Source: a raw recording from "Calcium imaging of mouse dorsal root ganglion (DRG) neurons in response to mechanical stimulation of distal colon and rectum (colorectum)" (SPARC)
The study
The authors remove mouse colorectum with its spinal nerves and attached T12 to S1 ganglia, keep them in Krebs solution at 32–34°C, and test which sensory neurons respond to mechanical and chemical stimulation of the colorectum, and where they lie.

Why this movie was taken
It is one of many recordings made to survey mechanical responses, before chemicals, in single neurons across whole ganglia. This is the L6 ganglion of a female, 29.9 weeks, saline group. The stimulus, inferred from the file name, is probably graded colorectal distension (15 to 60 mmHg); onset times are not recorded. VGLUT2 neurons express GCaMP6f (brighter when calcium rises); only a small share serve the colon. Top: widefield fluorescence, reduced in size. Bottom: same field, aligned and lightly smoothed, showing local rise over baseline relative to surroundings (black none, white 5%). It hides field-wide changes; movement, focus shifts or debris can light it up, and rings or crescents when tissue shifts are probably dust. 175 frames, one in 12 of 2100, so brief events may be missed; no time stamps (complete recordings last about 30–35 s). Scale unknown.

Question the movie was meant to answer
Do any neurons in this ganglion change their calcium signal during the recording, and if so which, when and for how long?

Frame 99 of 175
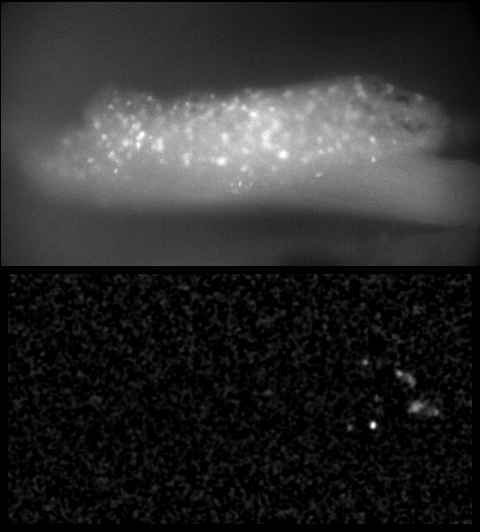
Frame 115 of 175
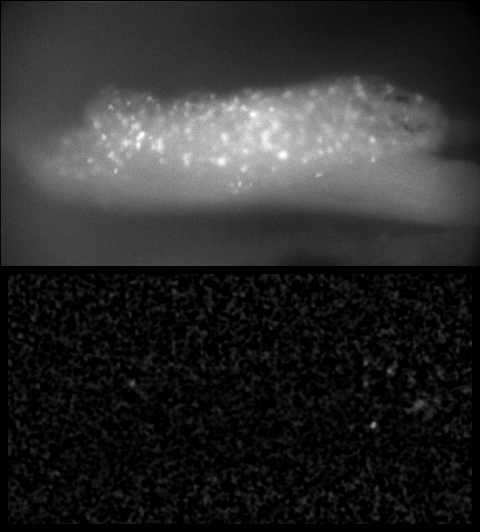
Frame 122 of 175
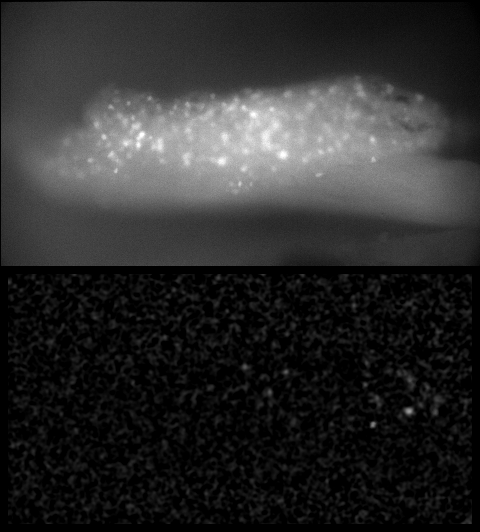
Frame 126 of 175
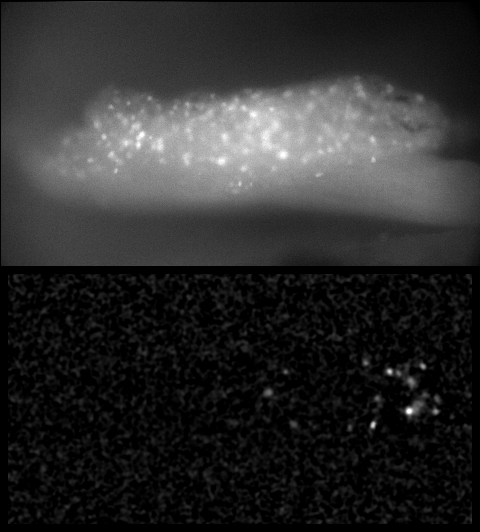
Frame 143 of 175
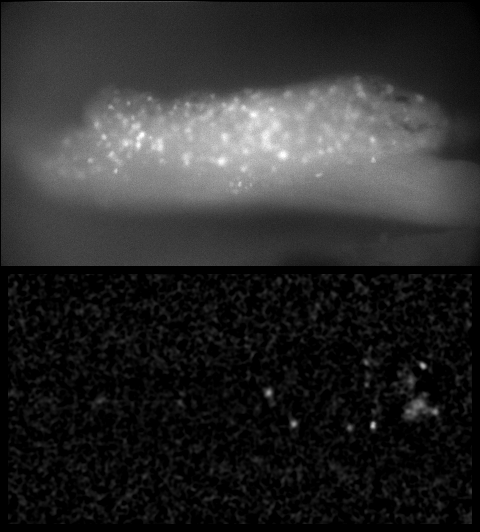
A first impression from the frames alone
Response delay collapses from about 3 s in the third episode to almost none in the fourth. Frames: one spot appears only near 105-107, about 16-18 displayed frames after the third shared onset, peaks near 109-110, and is gone in the lull. In the fourth episode it appears at 121-122, among the first and strongest signals, then sinks into a diffuse patch by about 130. Inference: a high-threshold afferent reached threshold late at one pressure and at once at the next, then adapted. Sensitisation by the third step would look the same. Latency may carry pressure information that a peak-amplitude survey would miss.

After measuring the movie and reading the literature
Gut nerve cell's "late" response starts promptly
A nerve cell that joined in only at the third and fourth presumed gut-stretch steps looked slow at first and fast later, but in this single recording it also gave a small early burst at the third step, so what changed was mainly when it was brightest, not when it began.

The decisive tests, full-rate timing and repeated or randomised pressures, cannot be run: the movie keeps one frame in 12, has one ascending series, and no other movie shows this cell usefully (0 of 5). What follows concerns one cell in one trial.

The finding says the cell answered the third episode about 3 s late and the fourth at once. The cell is real; the collapse in delay is not supported. A compact source is quiet through two episodes (0 of the first 85 raw frames above 3 SD), then strong in the third and fourth. Movement is at most 0.4 pixel and the two main peaks sit within half a pixel. That fits a neuron recruited only by stronger distension, although pressure is inferred from the file name.

A broad, dimmer neighbour touches the spot and lights up with the third episode, so by eye early light from the spot merges with it. Fitting both shapes to raw images shows a burst at 92-96, then the climb to 109. The burst exceeds 3 SD in 14 of 15 choices of neighbour shape, and none of 187 distant positions matches it. Against this, the weakest choice gives 2.6, and the null positions scatter by 2.5, so the burst is convincing rather than overwhelming.

Comparison signals first rise at a median of 90 in the third episode and 122 in the fourth; this cell starts at 92 and at 121-122. The first response is prompt both times. What changes is when the cell is brightest: 14 frames earlier in the fourth step, while 10 of 12 comparison signals move the other way. In the fourth step it dims and rises again at 139-142, so simple adaptation is not enough, but I cannot show it falls fully silent between: that depended on a template drawn from those frames.

Processing could mislead in three ways. Smoothing of the lower panel blurs onset by about a frame, so I relied on the raw panel. Widefield light sums depth, so two stacked cells remain possible. Sampling one frame in 12 may hide brief events. None explains an apparent delay of 16-18 frames; merging with the neighbour does.

Why the peak moves is untested. Pressure and sensitisation are confounded, and gut contraction was not recorded; other cells do not share the burst times.

The nearest paper opened, PMC6513768, already describes high-threshold colorectal afferents in L6, and the source paper uses that class. Only the shift in burst weight in one cell is left as new.

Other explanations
1. True latency collapse (the reader's view): needs the spot silent until about 100-103. Survives only if the 92-96 burst is patch spill-over or another cell at the same point. About 0.15. The test that would decide it, full-rate data and repeated or randomised pressures, cannot be run here.
2. Two neurons superimposed in depth (one firing at 94 and 126, another at 109 and 141): positions agree within about 1 px, which does not exclude it in widefield. About 0.1.
3. Gut contraction or pressure fluctuation shaping the bursts (spacing 15, 17, 15 frames): no pressure or gut record. Correlation of 15 other signals with the spot over 90-148 is -0.24 to 0.52, and only 2 of 12 comparison signals shift their peak earlier as the spot does. About 0.25, compatible with the best explanation.
4. Sensitisation by step 3 enlarging the opening burst of step 4: inseparable from pressure in one ascending series. About 0.2, also compatible.
5. Movement or focus artefact: shifts at most 0.4 px, compact raw source. About 0.03.

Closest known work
Nearest: PMC6513768 (opened by passages). Same preparation, stimulus and indicator; 18.2% of L6 colorectal afferents are high-threshold muscular, clustered in caudal L6. Same: an L6 cell silent at low steps and recruited at high ones, near one end (which end is caudal is not known here). Differs: passages found report no latency or within-step bursts. Left as new: only the shift of the larger burst from late to early in one cell.
PMC7991386 (opened): same lab, method and classes; no latency analysis in what I read.
PMC6971316 (opened by passages): colonic splanchnic nerve; peak in the first 15 s against later sustained firing. Differs: whole nerve, minutes-long.
PMC3791392 (opened by passages): maintained calcium discharge in mouse rectal afferent endings with stretch, muscle paralysed; no comparison of latency across steps found.

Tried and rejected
Simple disk trace alone (contaminated by the patch); ring subtraction on the patch side (early burst 4.7 SD at frame 94); five shifted templates, replaced by 187 null positions and 15 template sets; search for a partner trace in Lyr2 (best pixel r 0.71 at (420,139), the patch); latency survey in other distension movies (abandoned; first attempt in a check used the wrong panel layout for three movies); shared rhythm with other cells (not found). My earlier statement of complete silence at 130-138 is withdrawn: it depended on a template taken from those frames.

